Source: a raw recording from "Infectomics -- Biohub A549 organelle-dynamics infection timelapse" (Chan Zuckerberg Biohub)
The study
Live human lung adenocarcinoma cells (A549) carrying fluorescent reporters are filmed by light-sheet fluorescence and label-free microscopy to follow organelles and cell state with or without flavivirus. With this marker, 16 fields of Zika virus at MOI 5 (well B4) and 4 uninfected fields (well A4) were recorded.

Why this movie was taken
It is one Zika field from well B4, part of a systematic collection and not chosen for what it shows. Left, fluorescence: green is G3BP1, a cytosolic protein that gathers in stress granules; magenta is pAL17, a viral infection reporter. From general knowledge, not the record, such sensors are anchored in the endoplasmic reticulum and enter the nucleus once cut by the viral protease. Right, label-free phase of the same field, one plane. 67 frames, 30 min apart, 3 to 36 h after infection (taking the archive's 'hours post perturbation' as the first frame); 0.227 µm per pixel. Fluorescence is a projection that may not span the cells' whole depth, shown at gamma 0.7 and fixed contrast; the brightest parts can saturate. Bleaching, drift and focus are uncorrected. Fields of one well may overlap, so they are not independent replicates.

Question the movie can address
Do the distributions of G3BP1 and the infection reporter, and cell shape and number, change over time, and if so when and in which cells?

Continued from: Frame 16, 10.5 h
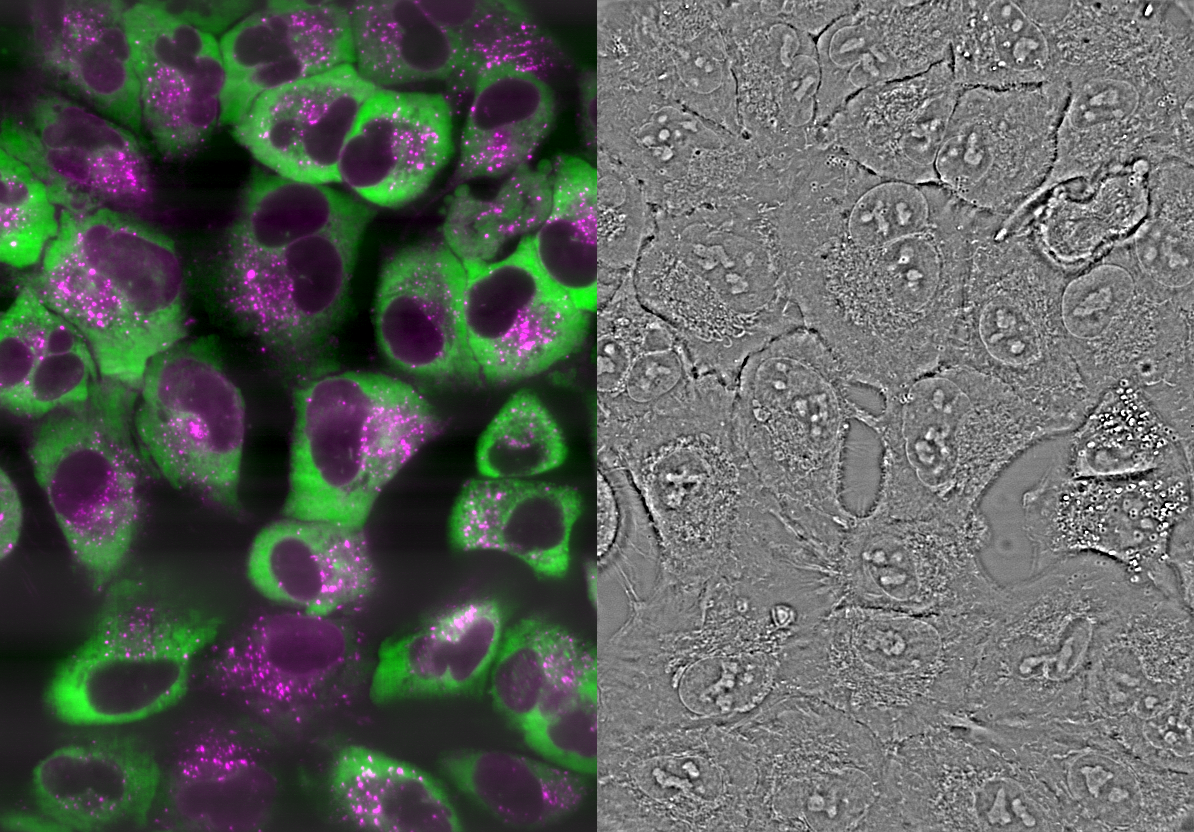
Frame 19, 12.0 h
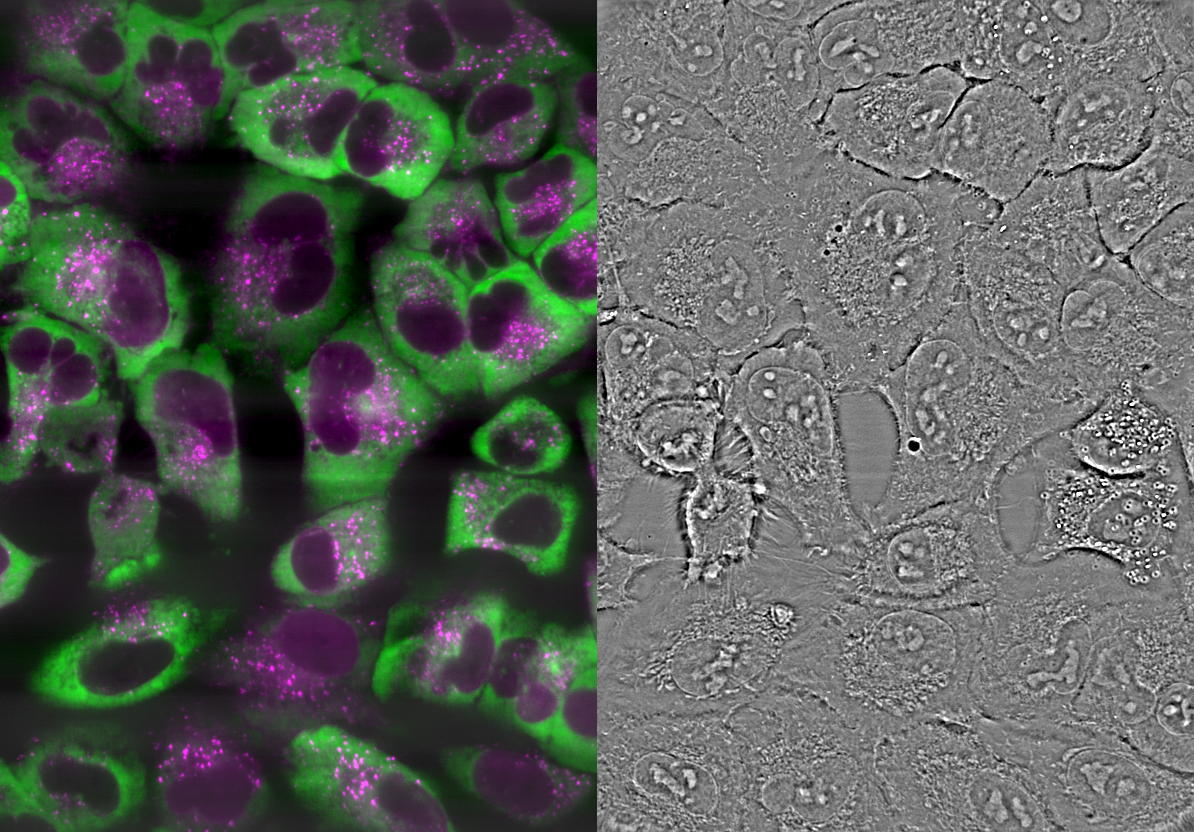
Two divisions finish in this interval, so the culture is still cycling 12 h into Zika exposure. The right-hand mitotic cell, whose fate I left open, divided: by 11.0 h there are two daughters with small re-formed nuclei, and they flatten into the sheet by 12.0 h. The cell left of the central daughters still has an intact nucleus at 11.0 h. By 11.5 h its envelope has broken down, letting G3BP1 into the former nuclear region around a patchy excluded zone, probably chromosomes. By 12.0 h it has cleaved into two ruffled or blebbing daughters held by retraction fibres. The bright G3BP1 at the lower daughter's margin is probably cytoplasm in cortical blebs, not stress granules.

Several interphase nuclei, and one newborn's, become deeply lobed around juxtanuclear reporter clusters, probably where centrosomal microtubules indent them. Uninfected fields of the same experiment also contain lobed nuclei cupping reporter clusters, so lobing by itself is not a sign of infection. No nucleus shows a convincing reporter rise.

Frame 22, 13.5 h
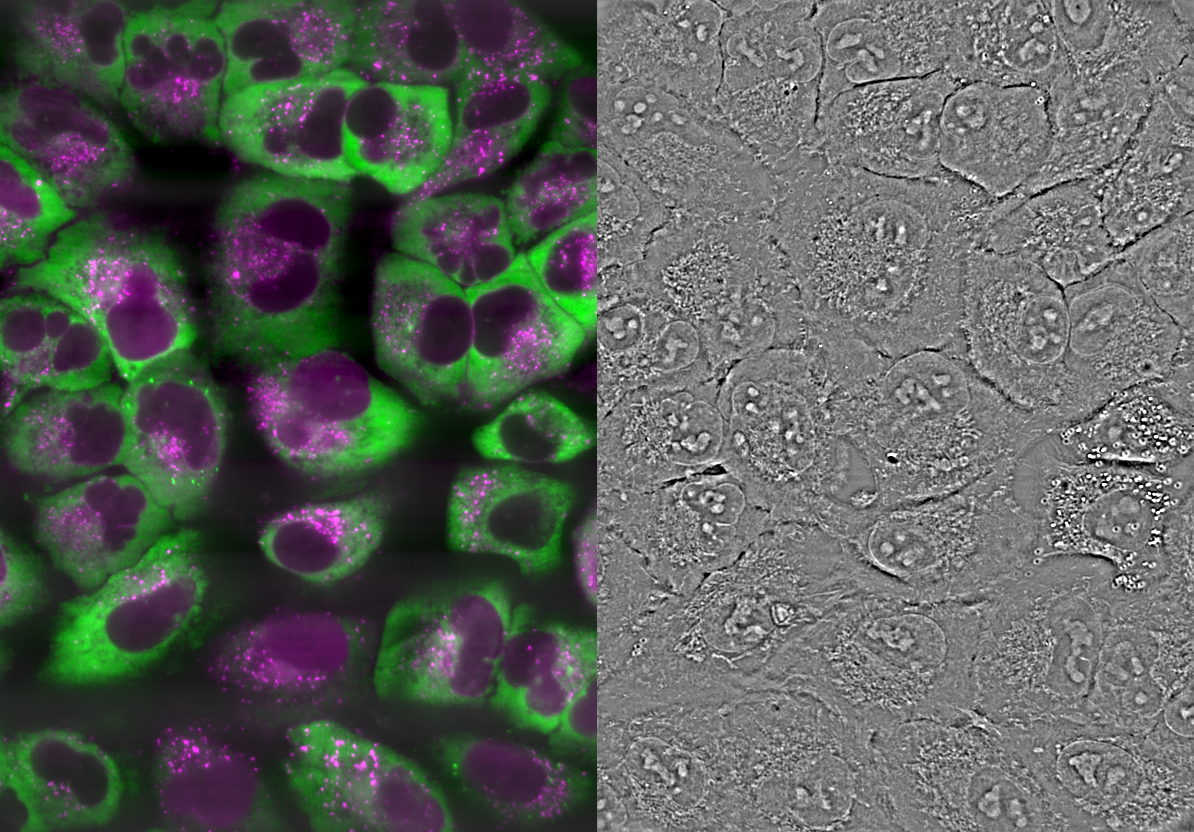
The newborn daughters re-enter the sheet quickly: by 12.5 h the blebbing left-hand pair has flattened, excluded G3BP1 from re-formed nuclei and gathered reporter puncta beside them. Both daughters' nuclei are already indented or become so by 13.5 h, so lobing can develop soon after mitosis, probably through pulling or crowding around the centrosome, without a clear sign of viral protease.

The left central daughter retracts its taper and broadens, while its neighbour moves most of its nucleus upward and concentrates G3BP1 cytoplasm on the opposite side. The opening between them shrinks to a remnant. From 13.0 h the left daughter shows several small peripheral G3BP1 foci, mostly separate from reporter. They could be early granules or membrane-edge material; its cytosolic G3BP1 remains diffuse.

The right central daughter's nucleus looks hazier beside its puncta, but its reporter level has been flat since 8 h, so the impression comes from its rounder, broader shape rather than new import. No field-wide rise is detectable either. The vesicle-packed pair survives.

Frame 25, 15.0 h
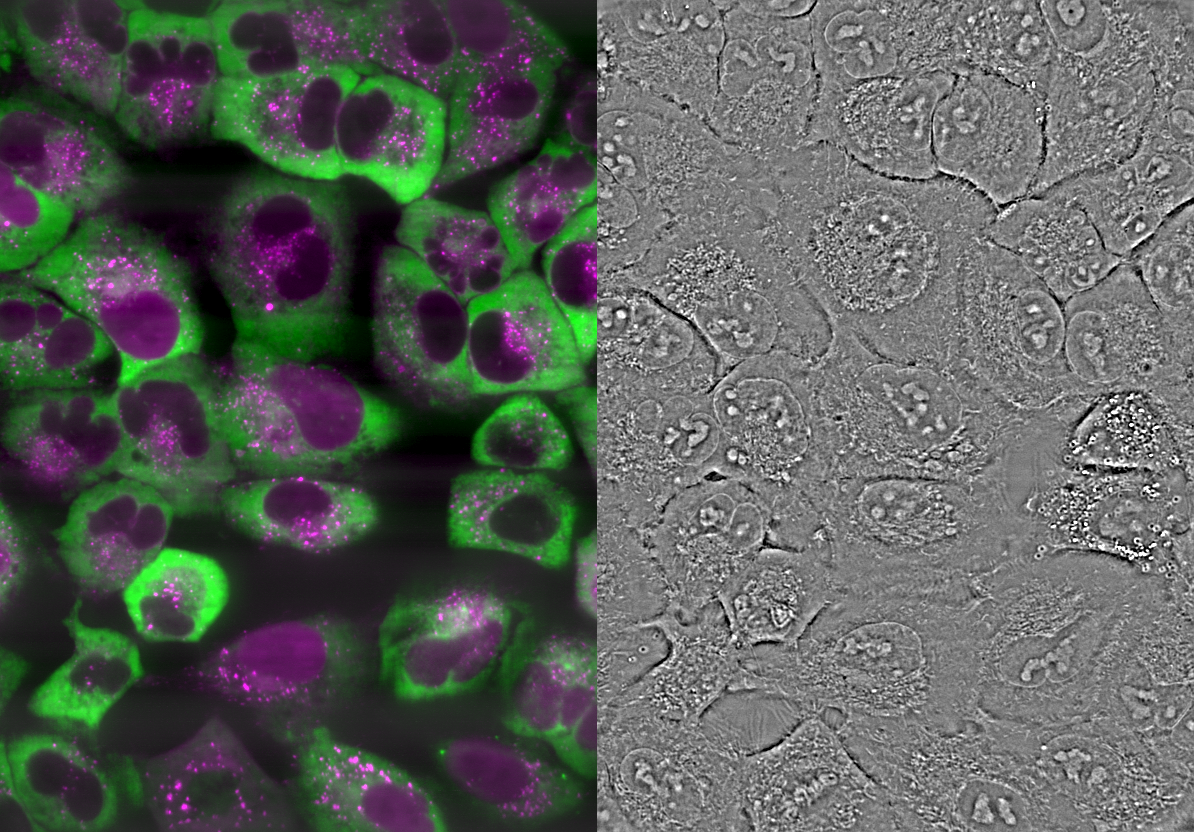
The culture keeps cycling at 15 h, and a mitosis now helps interpret the reporter haze. The bright lower-left cell has an intact nucleus at 13.5 h. By 14.0 h, while it is still spread, its envelope has opened and G3BP1 enters around a patchy chromosome zone. It rounds by 14.5 h and forms two daughters with small nuclei by 15.0 h.

A low-G3BP1 cell beneath it also enters M phase. At 15.0 h its nuclear reporter haze has given way to a darker centre surrounded by diffuse signal, and phase shows condensed, plate-like material, probably aligned chromosomes. The haze is therefore probably at least partly a soluble pool retained by the envelope, though whether protease produced it remains unknown.

The right central daughter's nucleus, steady through 14.0 h, begins to brighten at 14.5 h and is about a fifth above its earlier level by 15.0 h. The cell is not dividing, so this is a first hint of new nuclear import, still too small to rely on. Its sister's peripheral G3BP1 foci fade, arguing against a sustained stress-granule response, and the opening beside it closes. The upper vesicle-packed cell rounds at 14.5 h, then partly respreads.

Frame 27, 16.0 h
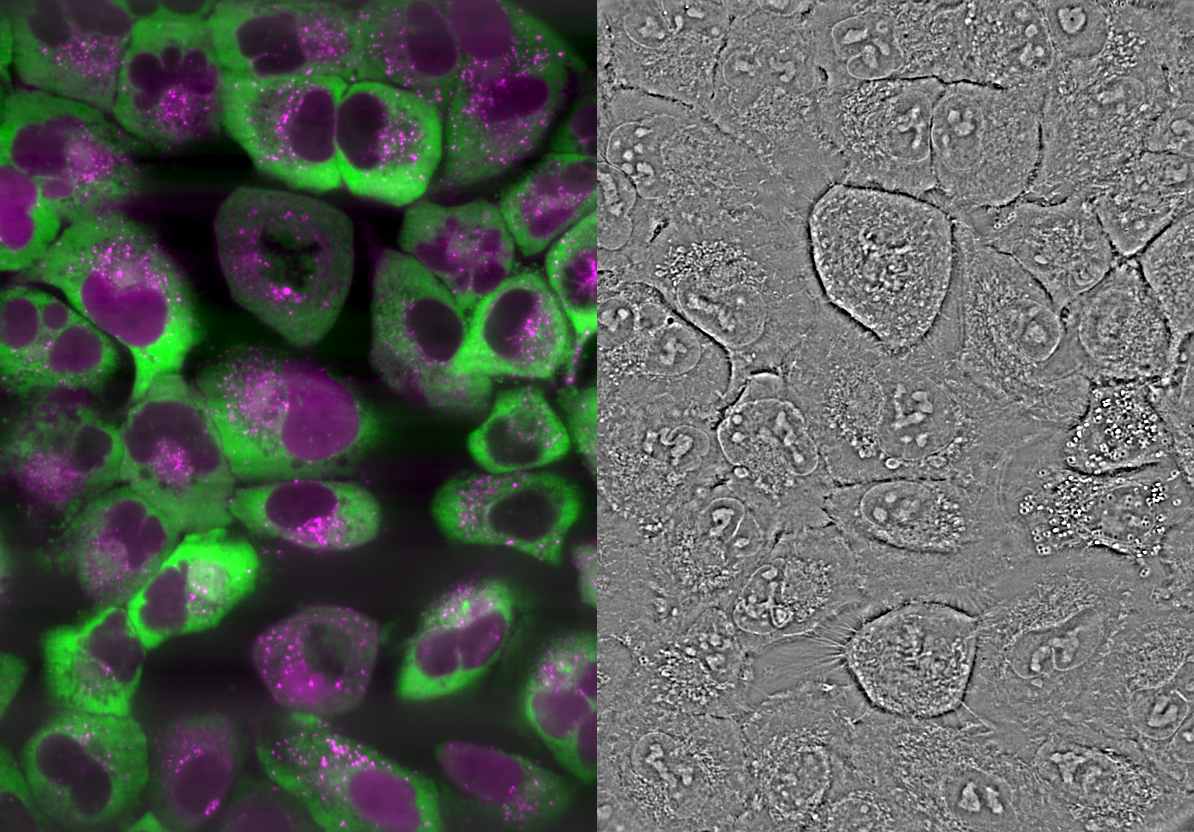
A first convincing reporter rise appears in an interphase nucleus, while three other cells pass through mitosis. The right central daughter's nucleus climbs steadily to about one and a half times its 8–14 h level by 16.0 h. The cell stays flat, so envelope breakdown cannot explain it; import of reporter freed by viral protease is the likely cause. A left-edge nucleus also looks more reporter-rich, though most of that cell is out of view.

The mitoses show how nuclear reporter behaves. The low-G3BP1 cell that was probably in metaphase at 15.0 h has a strongly ruffled outline at 15.5 h. By 16.0 h it has flattened, with at least one daughter nucleus holding reporter again. Above it, another hazy nucleus dims at 15.5 h as diffuse reporter appears in the cytoplasm, and by 16.0 h that cell has rounded on retraction fibres. Loss at envelope breakdown and return afterwards fit a soluble, re-imported pool.

The broad cell beneath the bright upper pair also opens its envelope by 15.5 h, admitting G3BP1 around probable chromosomes, then rounds. The newborn lower-left sisters respread and their nuclei become indented. G3BP1 forms no clear stress granules, and the vesicle-packed pair survives.

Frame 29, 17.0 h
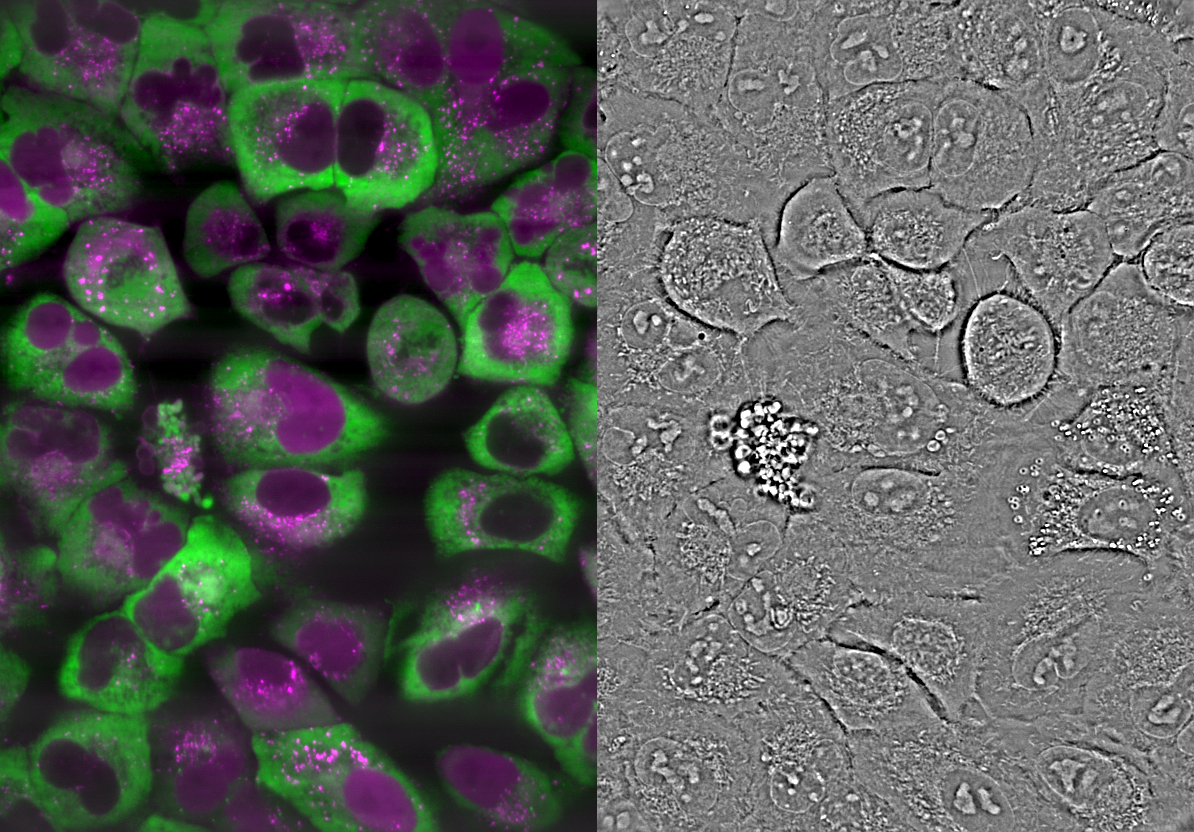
The first unmistakable death comes amid continued division, and it takes one of the two gap sisters. The left central daughter is flat with a lobed nucleus at 16.0 h. By 16.5 h it has collapsed into blebs and fragments, which stay clustered at 17.0 h. The speed suggests apoptosis, with caspases driving actomyosin contraction. G3BP1 in these fragments is packaged cytoplasm, not stress granules. Its nuclear reporter never rose before death, whereas its sister's nucleus keeps brightening, so Zika's role in this death is unproven.

The large hazy-nucleus cell above the dying one opens its envelope by 16.5 h, releasing its nuclear reporter. It still has a tail reaching the dying cell, then retracts it as it rounds.

The broad cell beneath the bright pair produces at least three daughters by 17.0 h, one with an additional small nucleus, probably a multipolar division from extra centrosomes. In other work Zika increased centriolar foci and multipolar spindles in HeLa cells [PMC5303270], but uninfected cancer cells make such errors too. The lower mitotic cell cleaves into two blebbing daughters that respread with reporter-containing nuclei, again supporting re-import. Another cell rounds for mitosis on the right.

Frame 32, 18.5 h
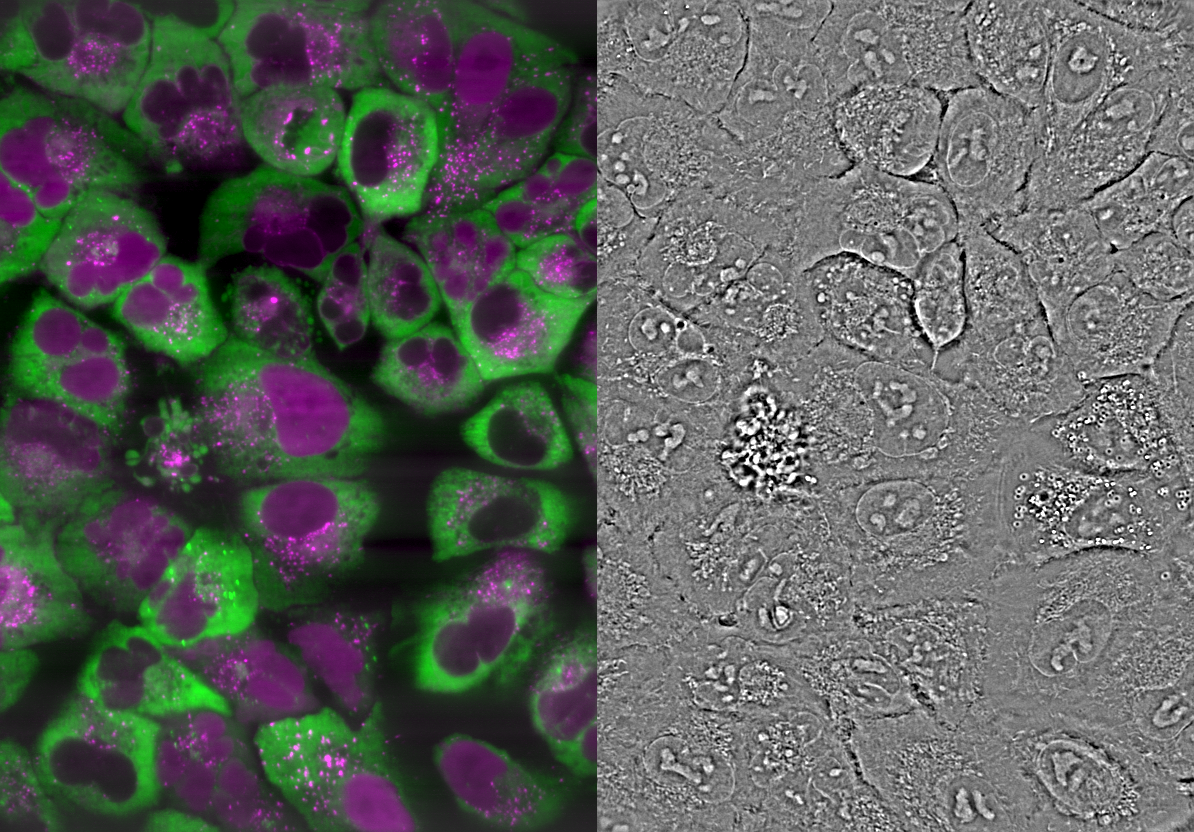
Two changes now spread: reporter fills nuclei, and G3BP1 starts to condense. The right central daughter's nucleus reaches nearly twice its 8–14 h level and well over twice its own cytoplasm, without dividing. Across the field roughly a quarter of nuclei outshine their surrounding cytoplasm at 18 h, whereas almost none do in two uninfected fields. Viral protease freeing the reporter is the simplest explanation.

In one bright lower-left newborn sister G3BP1 is diffuse at 17.5 h. By 18.0 h it forms discrete cytoplasmic foci, mostly separate from reporter, and they persist at 18.5 h. Translation arrest, perhaps through PKR sensing viral RNA, could cause this, as could high G3BP1 levels promoting condensation. At 18.5 h a small multipolar-division daughter also has peripheral G3BP1 droplets and dimmer cytosol, and a low-G3BP1 daughter below has a few foci. The droplets could instead be blebs.

That multipolar division partly failed: by 17.5–18.0 h its upper two daughters share one continuous cytoplasm around several nuclei, so their furrow probably regressed. The large hazy cell divides by 17.5 h, and reporter refills its daughters' indented nuclei. The right-hand mitotic cell divides by 18.0 h, while the left bright upper cell opens its envelope.

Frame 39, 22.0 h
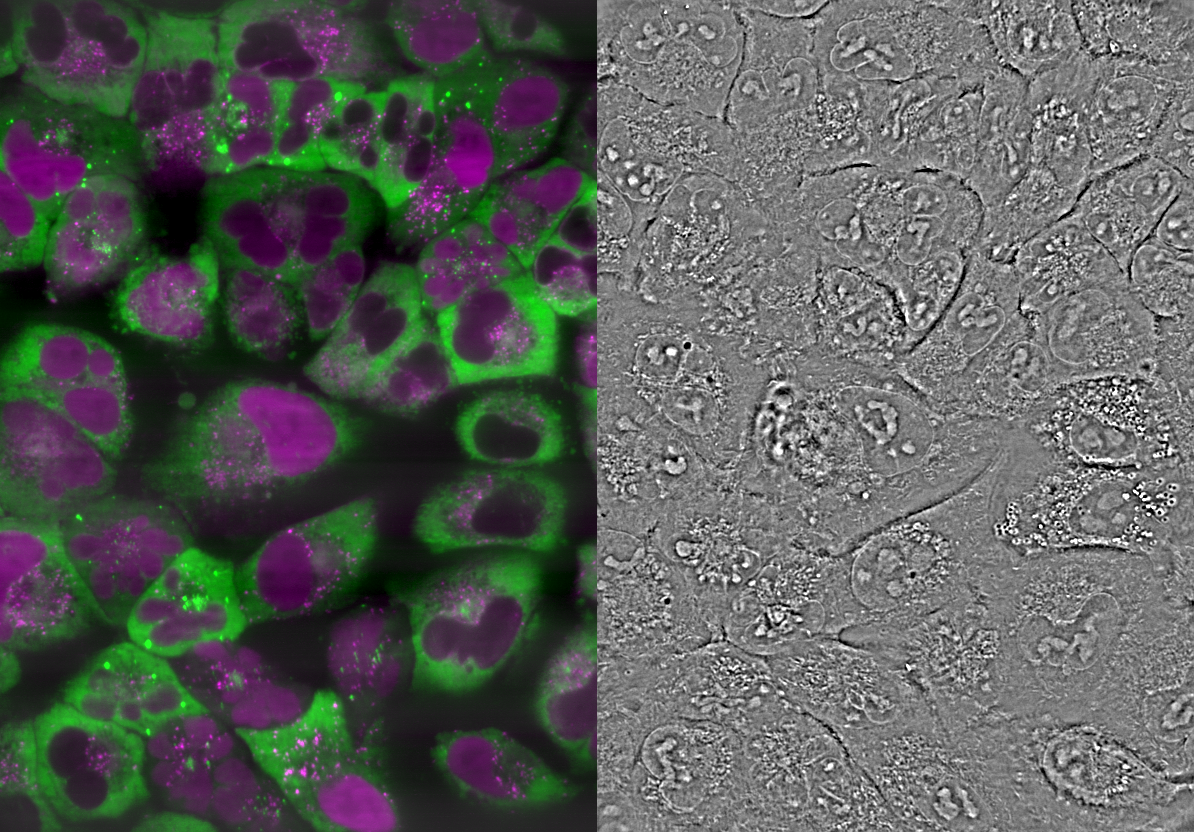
Reporter entry and G3BP1 condensation both spread through the field. About two fifths of nuclei now outshine their cytoplasm, including left-edge and upper-right nuclei that brighten over successive frames without dividing, and the right central daughter's nucleus holds about twice its 8–14 h level. Uninfected fields show nothing comparable, so protease cleavage is the likely cause.

Sharp G3BP1 spots are roughly four times as numerous as before 16 h, while uninfected fields, including cells as rich in G3BP1, stay nearly free of them. The left bright upper cell completes division by 19.0–19.5 h with diffuse G3BP1, but by 21.0 h its daughters contain bright cytoplasmic foci, mostly separate from reporter. The lower-left sister keeps its foci, and its own sister gains some. Stress granules after translation arrest would fit. Droplets around the small multipolar-division daughter stay marginal and thin out by 22.0 h, favouring blebs or edge material.

The right bright upper cell rounds at 20.0 h and divides by 21.0 h; its daughters' nuclei quickly become several separate lobes, perhaps from imperfect segregation.

The dead gap sister's fluorescence disappears between 20.0 and 21.0 h, while phase-dense remains overlap its living sister's cytoplasm, suggesting engulfment, though debris lying above it is possible. The vesicle-packed pair survives.

